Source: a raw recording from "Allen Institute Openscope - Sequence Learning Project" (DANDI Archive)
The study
Head-fixed mice on a wheel passively watch three 2 s natural movie clips (A, B, C) while a multi-plane two-photon microscope images four visual cortical areas at two depths. Random-order sessions precede and follow training on the fixed order A-B-C. The project asks whether cortical neurons come to predict a learned sequence, and whether this is common to several areas.

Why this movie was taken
It is one excerpt of many, not chosen for its content, and may be uneventful. Mouse 680787 (male, 103 days, Cux2-CreERT2;Camk2a-tTA;Ai93), after three training sessions, 66 min into a random-order session; anteromedial visual cortex (AM), 257 µm deep. GCaMP6f in upper-layer excitatory neurons brightens when a cell fires. Left: fluorescence. Right: dF/F against each pixel's clip median, black 0% to white +22%, extra smoothing; flickering speckle is noise. 142 frames over 59.26 s, about 0.42 s apart, four raw frames averaged each; 1.19 µm pixels. A, B, C or grey changes every 2 s (first onset in the clip: grey at 0.8 s); recorded running speed is 0 throughout. Motion-corrected by the authors; no bleaching correction. Single plane; fixed low-range contrast; brief events are blurred.

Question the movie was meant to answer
Does fluorescence in this AM field change during the clip, where and when, and does any change relate to the clips or grey screen?

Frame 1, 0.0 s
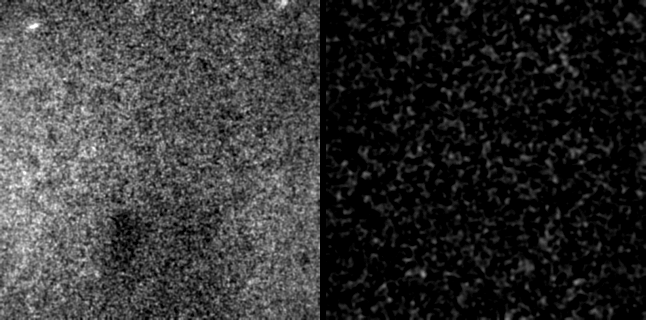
The tissue is anteromedial visual cortex (AM), a higher visual area of the mouse, seen 257 µm below the surface, where Cux2-positive excitatory neurons of layers 2/3 and 4 are expected. When such a neuron fires, calcium enters through voltage-gated channels and binds GCaMP6f, which brightens within tens to hundreds of milliseconds and fades over several hundred more, so even a short burst should span a frame or two here. In other work, AM receives input from primary visual cortex and thalamus, and superficial cells fire sparsely. The experiment asks whether training on A-B-C leaves neurons that anticipate the next clip; in this random-order session a learned expectation would often be violated.

At the start the population looks near its resting level. Diffuse fluorescence, probably from neuropil (packed dendrites and axons), dominates, and few cell bodies can be told apart. Two compact structures near one edge stand out, perhaps somata with high resting calcium or strong indicator expression; neither rises clearly above its own clip median in dF/F. The dim patch in the lower field is probably a blood vessel or its shadow. The dF/F speckle, including the slightly brighter spot low in the close-up, is not distinguishable from noise, so no cell can yet be called active. The mouse is stationary, and grey follows at 0.8 s.

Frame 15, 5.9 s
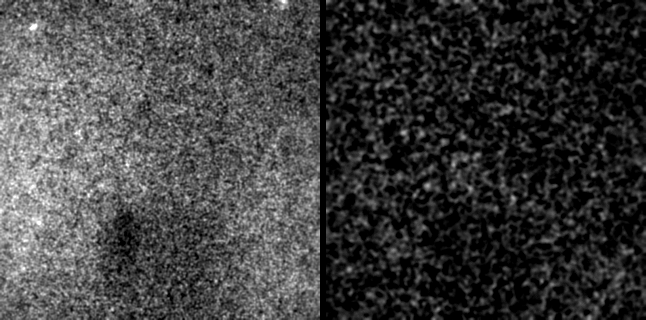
The AM population may be drifting slightly upward in activity, but no neuron fires a burst that can be resolved. Faint dF/F is more widespread at 5.9 s than at 0.8 s, with soft, ill-defined patches in the middle and lower field. The path there is uneven: higher at 2.1 s, lower at 2.9 s, back to its opening level at 4.2 s, then higher again. If real, this is probably weak calcium entry spread over many dendrites and axons, since a spiking soma should appear as a compact, cell-sized spot. A small change in focus or detected light could look similar.

The rise at 2.1 s falls within the grey period, and the signal is lower just after the 2.8 s change, so onset-locked visual drive is not supported. The 5.9 s patches come about 1 s after the 4.8 s change, but one coincidence cannot show a response. One compact bright structure dims at 3.8 s and returns without a clear dF/F rise; the change is within its frame-to-frame noise and the tissue does not shift sideways, so it is not evidence of firing.

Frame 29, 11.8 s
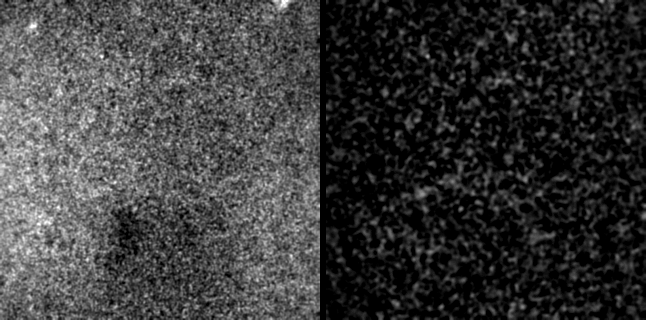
One AM neuron very probably fires a strong burst near the upper edge, the first clear single-cell event in the clip. A compact, soma-sized spot absent at 8.0 s is barely suggested at 8.4 s, saturates both the fluorescence and dF/F at 8.8 and 9.2 s, and leaves only a faint remnant by 9.7 s. This fast rise and fall within about a second fits spike-driven calcium entry followed by extrusion and unbinding from GCaMP6f. The surrounding neuropil does not brighten with it, as expected when superficial cells fire sparsely.

The burst falls at the 8.8 s stimulus change, but frame averaging and the hint at 8.4 s leave open whether it precedes or follows that change. One event cannot separate visual response, prediction and spontaneous firing. Two much fainter cell-sized patches, one close to the right edge at 6.7 s and one in the lower right at 6.3 and 6.7 s, are possible further cells that take up a little calcium before or at the 6.8 s change.

The diffuse dF/F is lower at 8.0 and 9.7 s, highest at 10.9 s, then lower again at 11.8 s, yet throughout it stays above the level of the first second, so the slow rise suggested earlier has flattened rather than reversed.

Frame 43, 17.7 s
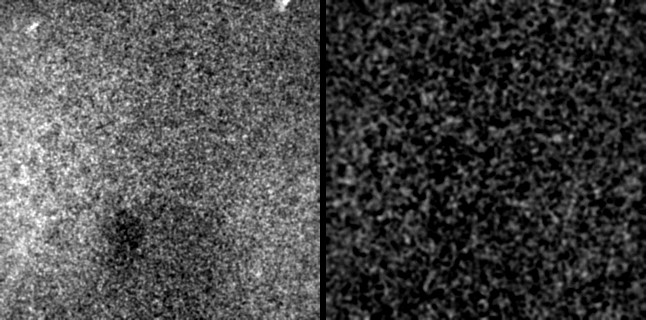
The AM neuropil probably takes up slightly more calcium at the end of this interval, while no single neuron fires a resolvable burst. Diffuse dF/F falls at 12.6 s, rises at 14.7 s, eases by 16.8 s, then rises again at 17.7 s across the whole field, about equally on both sides. The rise has no cell-sized centre, so weak, shared input to many dendrites and axons fits better than one spiking soma. The tissue neither shifts sideways nor gains texture beyond what the extra brightness explains, so movement or a focus change is unlikely here, but a brief change in illumination or detected light would look the same.

The two rises do not share a stimulus phase: 14.7 s lies at about the 14.8 s change, whereas 17.7 s comes about 0.9 s after the 16.8 s change. A consistent onset response is therefore not supported; spontaneous network fluctuation is a plausible alternative. The neuron that burst at 8.8 s shows no repeat in these frames, which is compatible with sparse firing.

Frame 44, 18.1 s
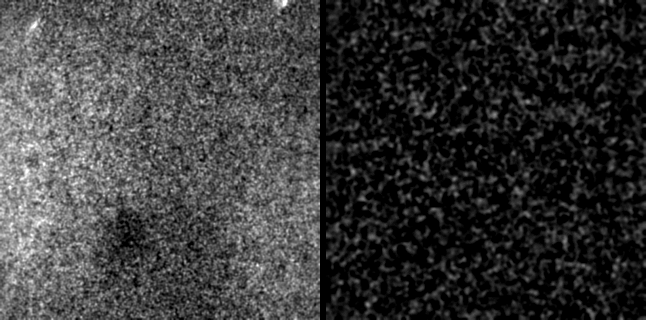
The AM neuropil returns toward its resting level, and no neuron fires a resolvable burst. The diffuse dF/F seen at 17.7 s falls within a single 0.42 s step over the whole field, and no cell-sized spot remains or appears. GCaMP6f could fade this much in that time if a small calcium rise had just ended, but a field-wide drop this quick also fits a brief change in illumination or detected light. The tissue does not move sideways and keeps its texture through the step, so a shift in position or focus is a poorer explanation.

The earlier reading of probable calcium uptake at 17.7 s should therefore be weakened to possible. The fall comes about 1.3 s after the 16.8 s change and before the one at 18.8 s, so no stimulus onset or offset explains it. The neuron that burst at 8.8 s stays quiet.

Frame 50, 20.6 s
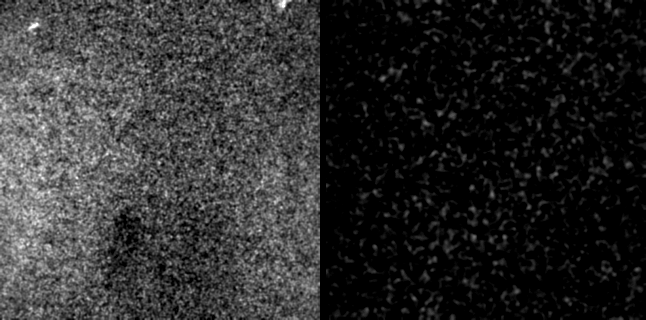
The AM neuropil settles to its quietest state so far, after one brief, faint rise on the left side of the field. That rise appears at 18.9 s, has no cell-sized centre and is gone by 19.3 s; dF/F then recovers only slightly at 19.8 s and is sparse by 20.6 s. At 18.9 s the right side stays flat, which a uniform change in light would not produce, so a weak input shared by local dendrites and axons is possible. The tissue does not shift sideways, though a slight tilt in focus remains an alternative.

The 18.9 s rise falls at the 18.8 s change, but rises at other phases and the lack of a sustained response leave a visual link unproven. A small, soft patch at the lower edge at 20.2 s, barely visible at 20.6 s, could be a weakly active cell or an edge effect. The neuron that burst at 8.8 s stays silent.

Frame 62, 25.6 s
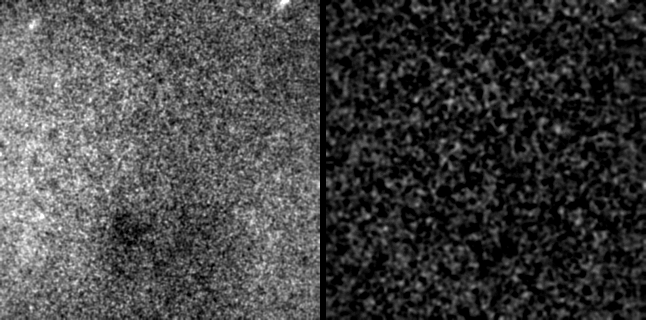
The AM neuropil makes its largest single-step rise so far at the end of this interval, probably a calcium rise, while no neuron fires a resolvable burst. Diffuse dF/F climbs modestly at 21.4 and 22.3 s, eases at 23.1 s, is nearly absent at 24.0 s and still sparse through 25.2 s, then spreads evenly across almost the whole field at 25.6 s. The level reached is similar to those at 10.9 and 17.7 s; it is the low starting point that makes the step large. With no cell-sized centre, weak input shared by many dendrites and axons fits, though a change in detected light remains possible. Tissue texture is softer than the dimming alone explains between 24.0 and 25.2 s and recovers at 25.6 s, so a small focus change may add to the step. The compact structure near the upper left corner stays within its usual noise.

The screen is grey throughout this interval, from 18.8 s on, with one grey presentation simply following another. Nothing on the screen changes at 24.8 s, so this rise cannot be a response to a new clip; spontaneous or state-related input is more plausible. The neuron that burst at 8.8 s shows no repeat.

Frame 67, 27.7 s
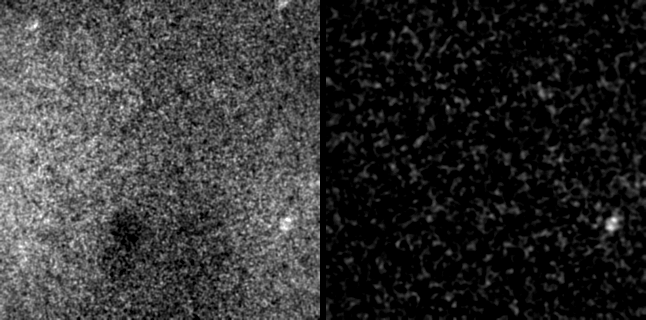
A second AM neuron very probably fires toward the right side of the lower field: a soma-sized spot absent at 26.9 s is bright in fluorescence and dF/F at 27.3 s and remains so at 27.7 s. Calcium entering over one or more closely spaced spikes would explain the abrupt rise, and either continued firing or slow GCaMP6f decay could sustain it. The neuron appears 0.1 to 0.5 s after the 26.8 s change, a plausible visual delay, but a single event cannot rule out spontaneous firing.

The neuropil moves independently of this neuron. Its 25.6 s rise persists through 26.5 s, then falls at 26.9 s, partly recovers at 27.3 s and is sparse by 27.7 s. Lasting nearly a second makes single-frame noise less likely, but not a focus change. A small spot at the right edge at 26.5 s, fading at 26.9 s, might be a third, weakly active cell cut off by the border. The 8.8 s neuron stays quiet.

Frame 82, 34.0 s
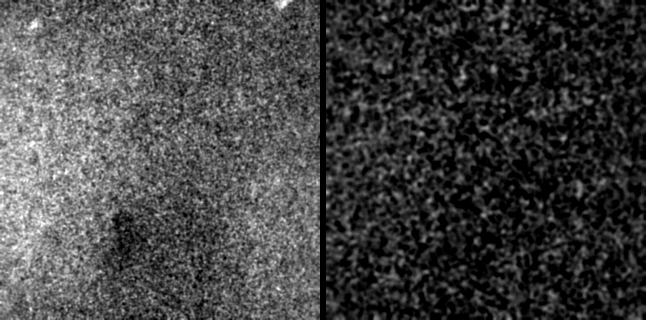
The upper-edge neuron that burst at 8.8 s very probably fires again, this time building over about a second: its soma is absent at 31.1 s, faintly raised at 31.5 s, bright at 31.9 s, brighter still at 32.4 and 32.8 s, then fades through 33.6 s and is almost gone by 34.0 s. Both events have the same centre to within about two micrometres. The build-up suggests repeated spikes adding calcium faster than the cell clears it. Both signals are strong at a stimulus change (8.8 and 32.8 s), but this one began about a second earlier, while the screen was grey, so neither the new onset nor clip content started it. Spontaneous firing, a late effect of the clip ending at 30.8 s, or anticipation could explain it. The lower-right neuron is still fading at 28.2 s and silent by 28.6 s, which fits a brief burst.

The neuropil brightens weakly at 29.8 s, more at 31.9 s, mainly in the upper and right field, and broadly at 34.0 s, strongest on the left. These rises come 1.0 to 1.2 s after a change, with lower signal between, hinting at stimulus locking; yet the low signal at 24.0 s, at the same phase, argues against a fixed response. A change in detected light remains possible.

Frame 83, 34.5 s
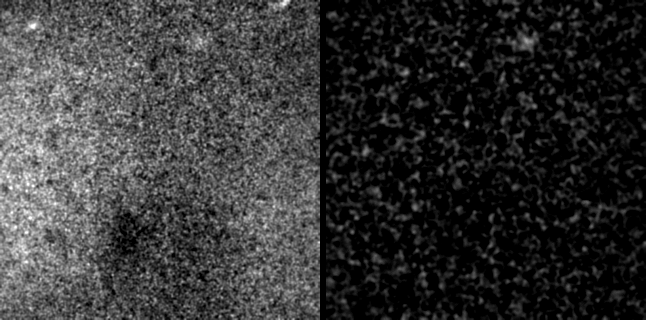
A neuron in the upper part of the field, below the upper-edge cell, probably begins to take up calcium while the surrounding neuropil returns toward rest. A soft patch, soma-sized or slightly larger, that was not distinct at 34.0 s now stands out weakly in both fluorescence and dF/F. A few spikes, or stronger firing in a cell slightly out of focus, could produce this faint, blurred signal. It appears about 1.7 s after the 32.8 s change and before the one at 34.8 s, so stimulus onset is an unlikely trigger; late clip content, anticipation or spontaneous firing remain open.

The diffuse dF/F of 34.0 s drops across the field within one 0.42 s step, most clearly on the left, where it had been highest. GCaMP6f decay could allow this. The tissue keeps its position and texture through the step, so movement or a focus shift is unlikely, while a change in detected light remains possible. The upper-edge neuron is now quiet.

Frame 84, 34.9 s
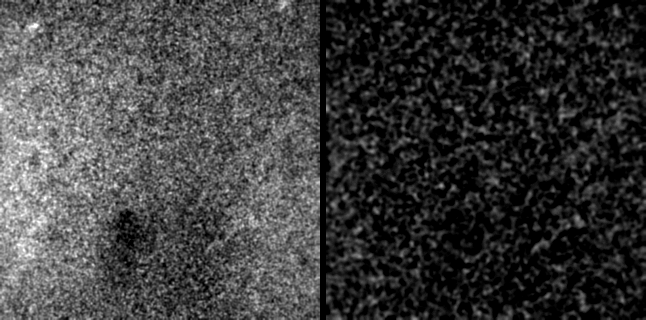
The weakly active neuron in the upper field is already back near rest. Its soft patch has gone from both fluorescence and dF/F within one 0.42 s step. GCaMP6f can fade that fast after only a few spikes, so a brief, small calcium event remains likely: at 34.5 s the patch stood well above the usual speckle at that place. Seen clearly in only one frame, however, it cannot be confirmed, and my earlier wording that this cell "begins" to take up calcium implied a longer event than occurred.

The neuropil perhaps brightens slightly, with fine, faint dF/F a little more widespread and no cell-sized centre, but this is close to the usual frame-to-frame flicker. The compact structure at the upper edge holds its brightness, and the tissue stays in place and in focus. With the stimulus change at 34.8 s, this frame is too early to judge a visual response. The upper-edge neuron does not fire again.

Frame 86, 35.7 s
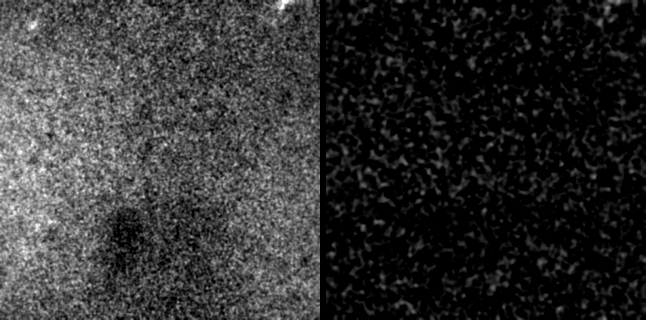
The AM neuropil settles back toward a quiet state while one compact structure at the upper edge brightens, possibly a weakly active soma. Diffuse dF/F thins over two steps, from 34.9 to 35.3 to 35.7 s, with no cell-sized centre, so the slight rise suggested at 34.9 s did not build. Fading calcium in dendrites and axons fits this, as does a small light change.

The compact structure at the upper edge, near the right corner, was dim at 34.9 s but bright at 35.3 and 35.7 s, with a faint dF/F patch at the same place. A global light loss would not brighten it, so either modest calcium entry or its return into focus could be responsible. The tissue around it shows no change in sharpness and the other compact structure does not brighten, which favours a small calcium rise, though it barely exceeds this structure's own noise.

The neuropil is low 0.9 s after the 34.8 s change, close to the phase of earlier rises, which further weakens a fixed onset response.

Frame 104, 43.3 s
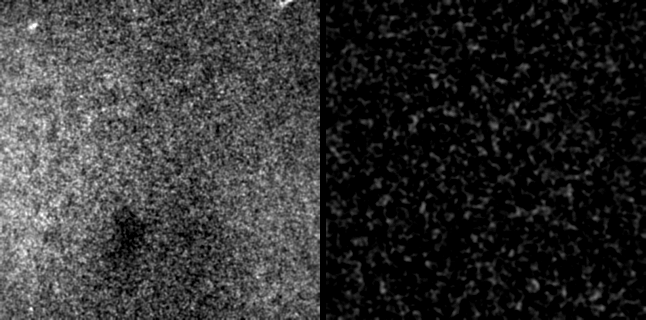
The compact structure near the upper left corner very probably is a neuron, and it fires once: its soma is at rest at 40.8 s, saturates dF/F at 41.2 s, is only faintly raised at 41.6 s and is back to rest by 42.0 s. The other compact structure does not brighten with it and the tissue does not shift, so this is calcium entry from a brief burst rather than movement. It comes about 0.3 s after the 40.9 s change to clip C, a plausible visual delay, but one event cannot exclude spontaneous firing.

The neuropil passes through another slow, weak fluctuation. Diffuse dF/F is raised at 37.0 s, mainly on the left, collapses for one frame at 37.4 s, is thin at 38.2 s, sparse at 39.5 and 40.8 s, and somewhat more widespread at 42.0 and 43.3 s. The left-sided rise is hard to explain by a uniform light change, so shared weak input to local dendrites and axons is plausible; the one-frame collapse is field-wide and could be optical.

The phases again disagree: the signal is raised 0.2 s after the 36.8 s change, yet low 0.7 s after the 38.8 s change. This favours spontaneous fluctuation over a fixed onset response, although clip-specific drive is not excluded. A small round patch low on the right at 43.3 s barely exceeds the speckle. The upper-edge neuron remains quiet.

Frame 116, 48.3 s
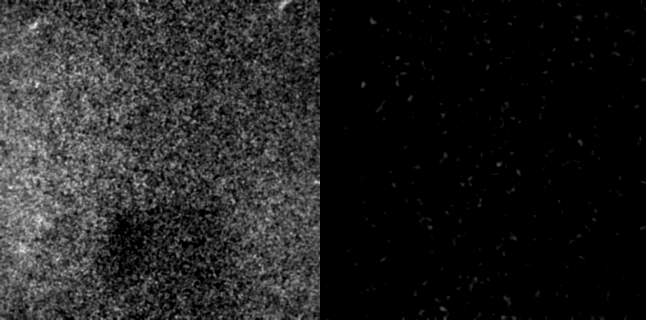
A neuron near the left edge of the lower field very probably fires a brief burst. Its soma is not distinct at 45.0 s, stands out strongly in both fluorescence and dF/F at 45.4 s, and leaves only a faint remnant at 45.8 s. Calcium entry during a short burst, then extrusion and GCaMP6f unbinding, fits this one-frame rise and fall. The burst comes while the surrounding neuropil is at one of its lowest levels so far, so this cell is driven separately. It falls about 0.5 s after clip A gives way to grey at 44.9 s; an offset response is possible, but so is spontaneous firing.

The neuropil stays low, with two weak fluctuations. Diffuse dF/F shifts toward the right and lower field at 44.1 s, nearly vanishes at 45.0 and 45.4 s, recovers partly, though still below its usual level, at 45.8 and 46.7 s with a dip between, then falls to its lowest level so far at 48.3 s. Tissue texture softens more than the dimming explains in a few of these frames, as at 46.2 and 47.9 s, so focus may contribute, and the vessel-like dim area looks broader because the whole field is dimmer. Small dark spots in the left neuropil may be unlabelled somata or small vessels.

The partial recovery comes 1.0 s and 1.9 s after the 44.8 s change but the signal is low 0.7 s and 1.5 s after the next, so a fixed onset response remains unsupported. The possible lower-right soma at 43.3 s does not persist and was probably noise.

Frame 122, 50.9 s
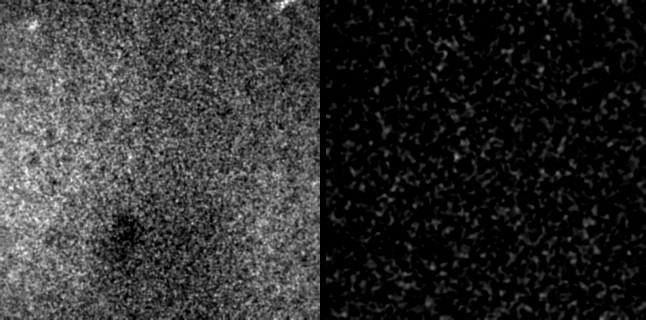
The AM neuropil stays at its lowest level so far, then recovers. Diffuse dF/F remains sparse from 48.3 to 50.0 s, spreads at 50.4 s and is moderate at 50.9 s, only about back to its usual level, without a cell-sized centre. Tissue texture is softer than the dimming alone explains from 48.8 to 50.0 s and sharpens again at 50.4 s, when small dark spots, perhaps unlabelled somata or small vessels, become clearer. A shift in focus is therefore a strong alternative to a fall and return of calcium in dendrites and axons.

The recovery is already under way before the 50.8 s change, so that onset cannot have started it, and the neuropil shows no clear increase in the first 1.2 s after the 48.8 s change.

The lower-right neuron that fired at 27.3 s is possibly active again. A faint soma-sized patch at its place stands above the local background from 48.8 to 50.0 s, clearest at 48.8 and 50.0 s, and is gone by 50.4 s. A few spikes over about a second would fit, but the patch is less than half as strong as the first event and coincides with the softer frames, so a change of focal plane could also reveal it. No neuron fires a strong burst.

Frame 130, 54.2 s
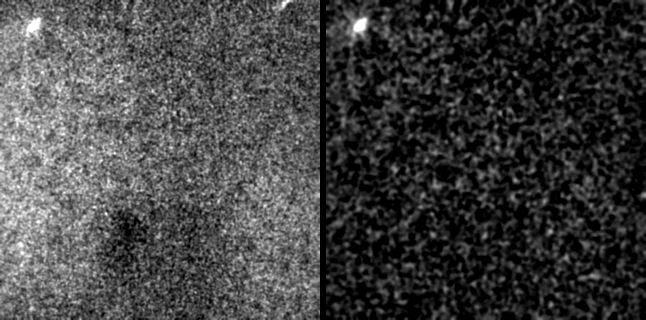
The neuron near the upper left corner very probably fires two more bursts, both longer than the one at 41.2 s. Its soma is dim at 50.9 s and saturates dF/F at 51.3 s. It stays moderately raised through 52.5 s, perhaps sustained by a few further spikes, and returns near baseline by 53.4 s as calcium is cleared and leaves GCaMP6f, then saturates again at 54.2 s. A faint slanted streak leading away from the soma at 51.3 s may be calcium in a dendrite. The other compact structure, cut by the upper edge, does not rise with either onset but brightens briefly at 52.1 s, with a weaker start at 51.7 s. This separate timing argues against a shared focus shift and suggests that it too is a neuron, probably firing a small burst.

The upper-left bursts come about 0.4 s after the 50.9 s change to clip C and 1.3 s into the grey that starts at 52.9 s. The first repeats the timing of the 41.2 s event, also just after C, but the second does not, so clip-specific drive and spontaneous firing both remain possible.

The neuropil brightens broadly with the second burst but only weakly and locally with the first, suggesting separate sources, perhaps with shared input at 54.2 s.

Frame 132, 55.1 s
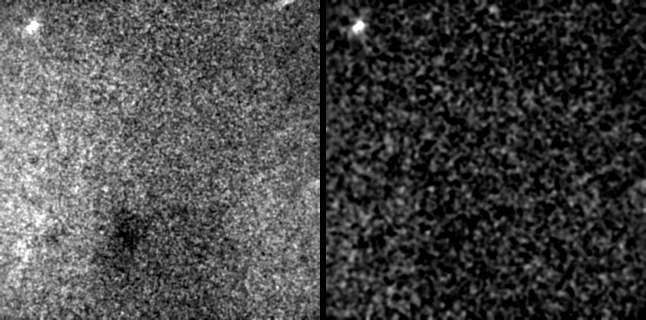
The upper-left neuron sustains its second burst and then begins to clear calcium. Its soma stays saturated and looks larger in dF/F at 54.6 s, then shrinks and dims by 55.1 s while remaining well above baseline. Continued spiking until about 54.6 s, followed by calcium extrusion and unbinding from GCaMP6f, would explain this. The burst started in the grey before the 54.8 s change and weakens across it, so that onset did not trigger it.

The neuropil follows a slightly different course. It stays well above its usual level throughout, eases a little at 54.6 s while the soma is at its strongest, and brightens again at 55.1 s, most in the lower left, as the soma fades. The soma and neuropil are therefore raised together over these frames, and only their peaks differ, so shared input at 54.2 s remains possible. The rise at 55.1 s comes about 0.3 s after the change to clip C, but it is a single frame on an already raised level. Texture grows only in proportion to brightness, so a focus shift is not needed to explain it, while a change in detected light remains possible.

A faint patch at the right edge at 55.1 s barely exceeds the speckle and lies well above the site suspected at 26.5 s, so it is not the same cell.

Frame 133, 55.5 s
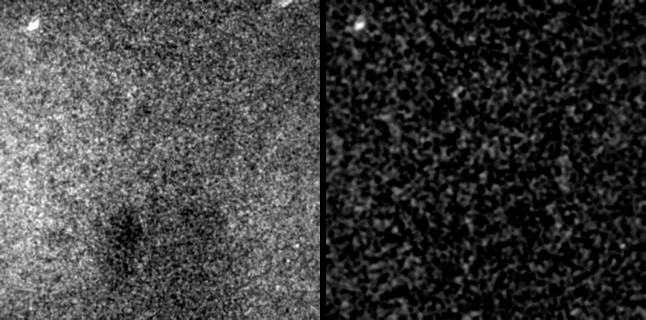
The upper-left neuron keeps clearing calcium, while the neuropil falls back from its brief rise. The soma's dF/F is smaller and somewhat dimmer than at 55.1 s but still well above baseline, about 0.9 s after the burst peaked. Its first burst in this pair faded over a similar time, so GCaMP6f decay is enough to explain this, although a few late spikes could be prolonging it. As the signal wanes, the soma regains the slanted outline it has at rest.

Diffuse dF/F drops within one step, most clearly in the lower field, where the rise had been strongest, but it is still above its usual level. The tissue keeps its position and its texture changes only slightly, so the step is probably a real fall in neuropil calcium or a change in detected light rather than a focus shift. Because the neuropil was already raised before the 54.8 s change and is falling 0.7 s after it, no sustained onset response is seen.

The suspected soma at the right edge is no longer distinct, leaving it unconfirmed. A faint elongated patch right of centre barely exceeds the speckle.

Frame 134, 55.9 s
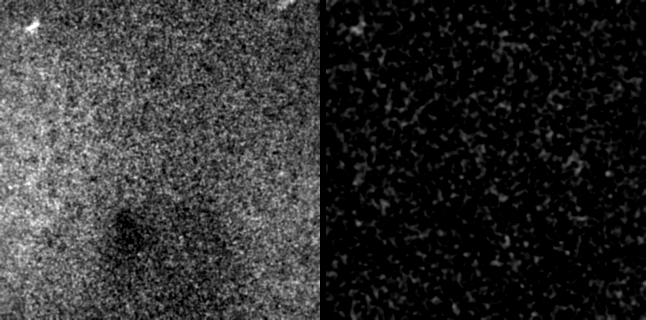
The upper-left neuron is still clearing its calcium. Its dF/F falls from a compact bright spot to a fainter, irregular patch about 1.3 s after its peak at 54.6 s, but much of this drop is shared with the whole field: relative to its immediate surroundings the soma dims only slightly and still stands out. Slow GCaMP6f decay, perhaps with a few late spikes, fits this better than a sudden end of the calcium signal. The soma is also bright in raw fluorescence, as expected from its high resting signal.

The neuropil drops sharply in this one step, on all sides, to slightly below its usual level, with no new cell-sized spot. It is not as low as around 24 or 48 s. The tissue stays in place and keeps its texture, so fading calcium or a change in detected light explains the fall better than defocus. The signal is low 1.1 s after the 54.8 s change, the phase of the rises at 29.8 to 34.0 s, further weakening a fixed onset response. A thin, faint line in the left neuropil could be a dendrite, but barely exceeds the speckle.

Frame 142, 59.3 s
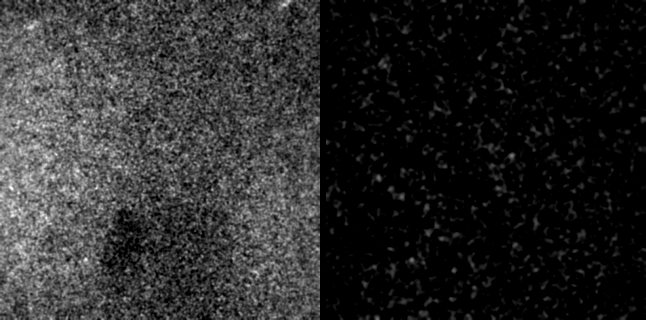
The upper-left neuron completes its recovery and fires no further burst. Its dF/F patch is gone by 56.3 s, and its raw fluorescence dims further by 59.3 s, as expected once calcium is back near rest.

The neuropil stays low, with small, diffuse fluctuations and no cell-sized centres. At 56.3 s the left side is slightly brighter than the right; the signal then dips at 56.7 s, recovers modestly at 57.2 and 57.6 s, and is sparse from 58.0 s to the end. The recovery follows the 56.8 s change by about 0.3 s, but it is no larger than the usual fluctuation, and the signal is low 0.5 s after the 58.8 s change. Shared weak input or a light change could cause it; bleaching may slightly deepen the late quiet.

Across the clip, sparse bursts came from at least four sites: the upper edge, lower right, lower left and upper left, with a probable small event in the neuron cut by the upper edge near the right corner. Several of them start within about half a second of a change, three of these at clip C, but others start late in a stimulus or during grey. With so few events and repeats, visual drive, prediction and spontaneous firing cannot be separated.

